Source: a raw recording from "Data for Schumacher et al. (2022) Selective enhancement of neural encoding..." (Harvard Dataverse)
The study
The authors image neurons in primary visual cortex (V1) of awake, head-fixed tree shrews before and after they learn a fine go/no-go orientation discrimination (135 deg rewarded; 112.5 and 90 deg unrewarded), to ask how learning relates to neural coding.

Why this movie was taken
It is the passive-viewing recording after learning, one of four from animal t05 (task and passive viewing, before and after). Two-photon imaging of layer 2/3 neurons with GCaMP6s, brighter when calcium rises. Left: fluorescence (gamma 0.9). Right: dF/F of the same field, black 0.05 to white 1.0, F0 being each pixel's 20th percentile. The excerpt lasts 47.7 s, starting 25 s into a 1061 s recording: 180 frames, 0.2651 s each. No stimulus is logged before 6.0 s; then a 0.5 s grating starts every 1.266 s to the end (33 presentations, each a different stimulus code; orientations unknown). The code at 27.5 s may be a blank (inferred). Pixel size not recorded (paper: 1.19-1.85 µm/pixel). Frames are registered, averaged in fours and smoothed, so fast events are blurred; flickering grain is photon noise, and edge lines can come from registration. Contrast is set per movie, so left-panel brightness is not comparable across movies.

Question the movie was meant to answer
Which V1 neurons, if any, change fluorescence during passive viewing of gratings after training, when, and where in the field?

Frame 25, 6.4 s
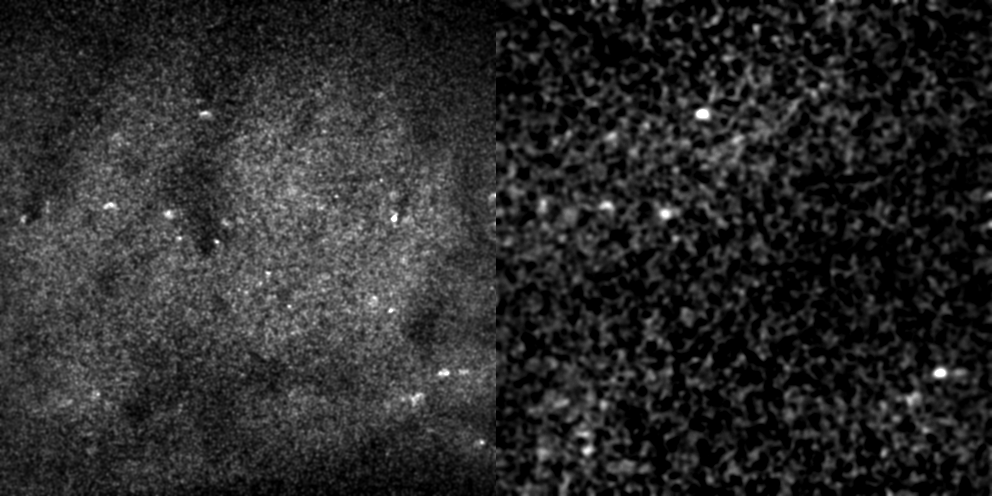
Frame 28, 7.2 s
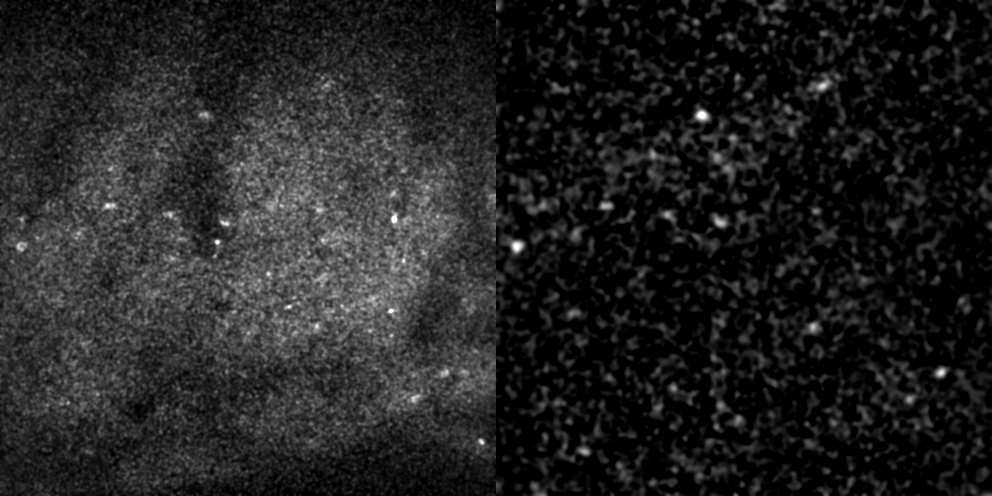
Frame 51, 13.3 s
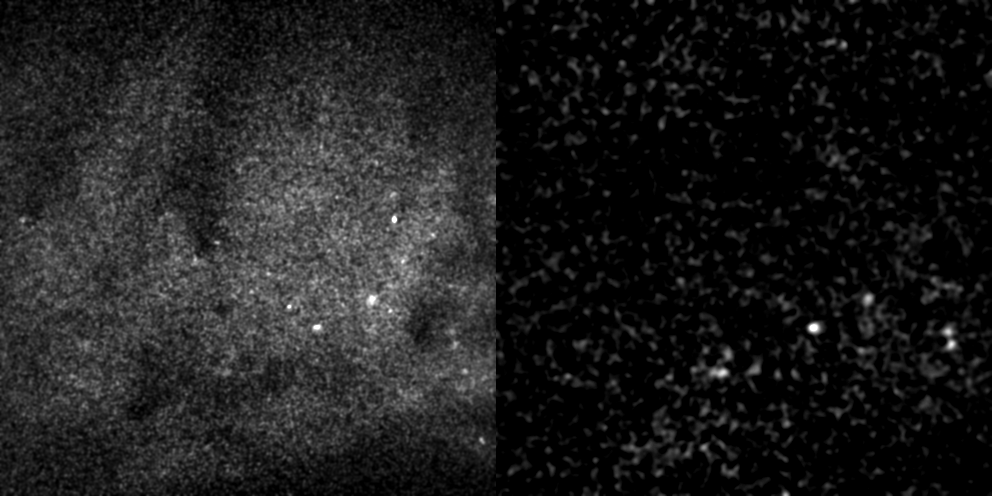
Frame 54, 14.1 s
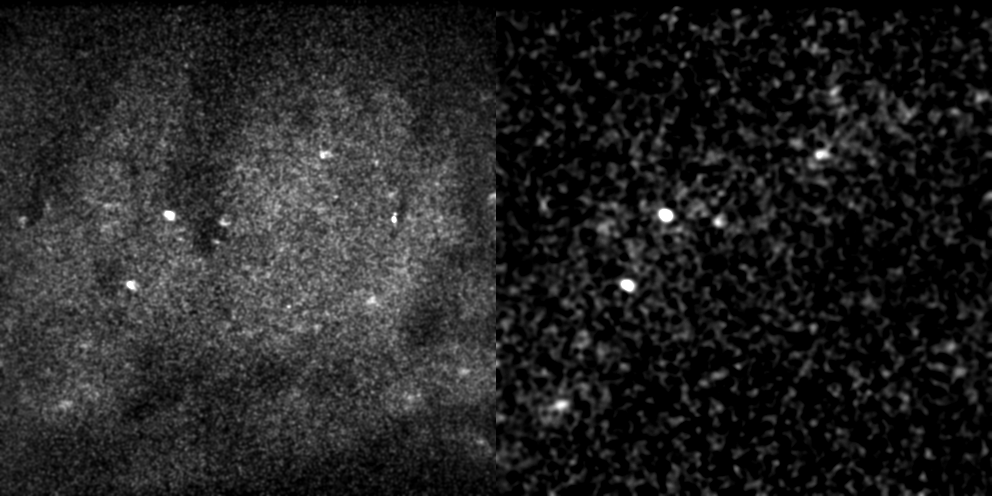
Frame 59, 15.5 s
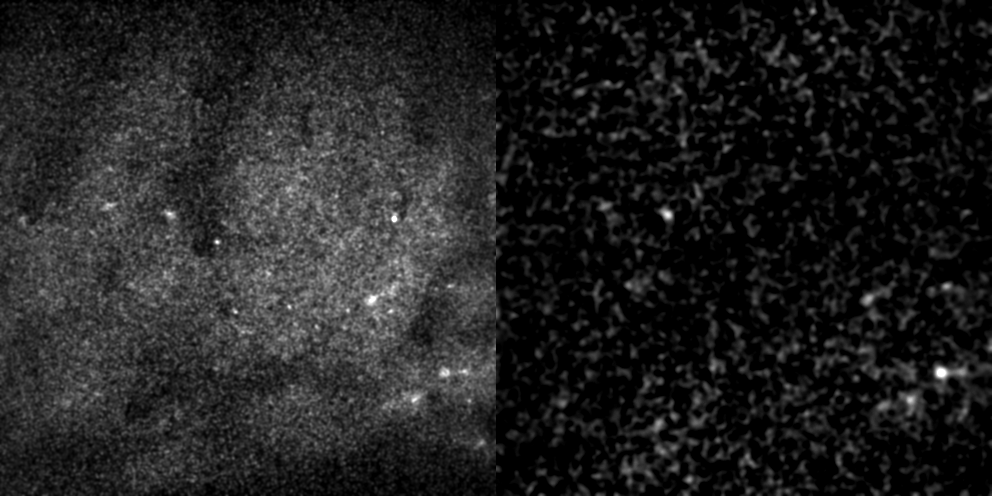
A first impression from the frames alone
Neuropil appears to switch between repeatable, spatially complementary patterns, possibly an orientation-domain map. Diffuse dF/F rises in separated patches (upper left near the shadow, lower left, lower right) at 6.4 and 10.7 s, and at least its upper or left part returns at 22.9, 32.0 and 39.4 s. A different pattern, running from the shadow's lower end toward the upper right, appears at 25.8 and 37.0 s. More right-sided patches appear at 8.0, 19.2, 21.6 and 46.1 s. Tree shrew V1 has a columnar orientation map (established). The notes treated each regional rise singly; their repetition suggests that neuropil carries a readable domain structure even where somata are sparse (inference).

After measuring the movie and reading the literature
Background glow maps stripes in shrew visual cortex
In one trained tree shrew, the faint glow between bright visual-cortex cells switches among recurring stripe-like patterns for 32 of 33 gratings shown, and the same layout is present before training; it is probably, though not directly proven to be, the known orientation map.

Tree shrew V1, unlike rodent V1, groups cells by preferred orientation (established). The first reader noticed that the dim glow between bright cells seemed to switch between recurring patches. The decisive label is missing: stimulus orientations are unknown and no stimulus recurs in the excerpt, so calling this an orientation map remains an inference.

The patches are real. With bright and active cells masked and slow calcium decay removed, a map built only from the before-learning movie appears in 32 of 33 presentations of the after-learning movie. The exception is the presumed blank. The reverse works for 33 of 33. The map explains only about half of each single response pattern (medians 42% and 51%).

The named frames mostly behave as described: upper-left, lower-left and lower-right patches rise together at 6.4 and 10.7 s and partly at 22.9, 32.0 and 39.4 s; an oblique band rises at 25.8 and 37.0 s. The 19.2 and 46.1 s frames fit the band. There are not two states: responses spread evenly round a circle. Some opposition in uncorrected maps is the previous response fading, and the count of opposed pairs depends on the decay assumed.

Tuning reverses across the bands at 200-240 pixels and recovers by 400-440, roughly 0.5-0.8 mm per cycle at the paper's pixel sizes. Only about one cycle fits in the field, so retinotopy or another grating feature is unlikely but not excluded.

Cells agree with the glow. Annulus-subtracted responses correlate positively with local neuropil in 89 of 92 cells after learning and 78 of 85 before; 57 and 47 do so individually. One session's map also predicts which distant cells share tuning in the other (r=.35, .25), though the effect on individual pairs is small. Scattered light from many same-domain cells may supply much of the glow; its source was not tested.

Artefacts do not account for it. Residual motion stays below 0.85 pixel. Stricter masking changes little. One component tracks brightness (r about .55), but the match survives its removal. Smoothing and averaging also apply to the pre-stimulus windows, which lack the map.

The result is mostly expected. The nearest opened paper, PMC5519560, shows grating-coding neuropil aligned with cells in mouse; PMC4956408 shows stable columnar calcium signals in macaque. The source paper could not be opened. What is left is the tree shrew case, and that maps before and after learning differ no more than halves of one session, in one animal without an untrained control.

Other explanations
1. Out-of-focus or scattered light from same-domain somata rather than axons and dendrites. Probably contributes; 30% that it is the larger source. For: agreement with cells. Against it as the whole cause: the map survives masking 39% of pixels. Columns would still follow; a purely neurite origin is not shown.
2. Retinotopy of a limited grating. For: only one cycle visible; grating size and position unknown. Against: even circular spread and return of positive correlation in both movies. 7%.
3. Another mapped grating feature (direction, spatial frequency, phase). Labels are absent and direction cannot be separated from orientation here. 8% as the main variable.
4. Static brightness, vessel shadow or F0 artefact. For: PC2 vs mean fluorescence .54-.59, so brightness shapes it. Against: two components (26% and 19% post) and the cross-session match remain after removing brightness, its square and gradients, and a static artefact cannot change with stimulus. <2%.
5. Calcium carryover making false opposites. Real in uncorrected maps (presentations 2 and 8). After correction, opposed pairs exceed the null at the assumed factor, but the count falls from 139 to 62 as the factor rises (nulls recomputed only at .74). The two-component structure and cross-session match hold at all five factors (lowest .93 and .90).
6. Motion or arousal. Residual motion is under 0.85 px in every frame, flat across stimulus phase, and weakly related to pattern amplitude in post (r=.18) and not in pre (.00). The 3.2 s field-wide event shows no domains. <2%.
7. Averaging, smoothing, registration or excerpting. Smoothing alone makes blobs, but pre-stimulus windows and the presumed blank pass through the same steps without the map, and torus-shifted maps of equal smoothness give fewer recurrences. <2%.

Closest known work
NEAREST OPENED: PMC5519560 (opened, passages): in mouse V1, two-photon neuropil patches encode grating direction with high accuracy, and in the quiet awake state their discriminability pattern correlates with nearby cells. Same: grating-coding neuropil aligned with somata, GCaMP6s among the indicators. Differs: mouse lacks columns. Left as new: the same kind of signal forms a cyclic band map in tree shrew that matches before and after training.
PMC4956408 (opened, passages): widefield GCaMP6f in behaving macaque V1 reads columnar orientation signals, robust over months. Differs: macaque, widefield, no orientation-learning comparison in the passages read.
PMC12545169 (opened, passages): states that tree shrew V1 has orderly orientation columns; Neuropixels study.
PMC3283456 (opened, passages): modelling paper on orientation maps in tree shrew, ferret and galago; cites Bosking 1997.
PMC7063058 (opened, passages): review; tree shrews have pinwheel maps.
PMC6793759 (Bosking 1997): tried, not in the open collection; probably the nearest primary map, content not read.
No opened paper showed a tree shrew two-photon neuropil map; all 10 searches were used.

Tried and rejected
- Plain pre-stimulus subtraction: false negative maps after strong responses; replaced by decay-corrected maps, then tested across five decay factors.
- Cross-session comparison without alignment: .92 and .82, improved to .95 and .92 at the tissue offset.
- Decoding orientation or same-stimulus repeats: impossible, codes are shuffled without a key and do not recur.
- Vertical-only displacement profile: blurs periodicity because bands are oblique; replaced by the band-normal profile. The band-normal axis was chosen as the one with the deepest trough, which favours a strong trough but not the later recovery.
- First motion test failed on a library argument; rerun with a positive control.
- Source paper and Bosking 1997 closed; an eleventh search refused.

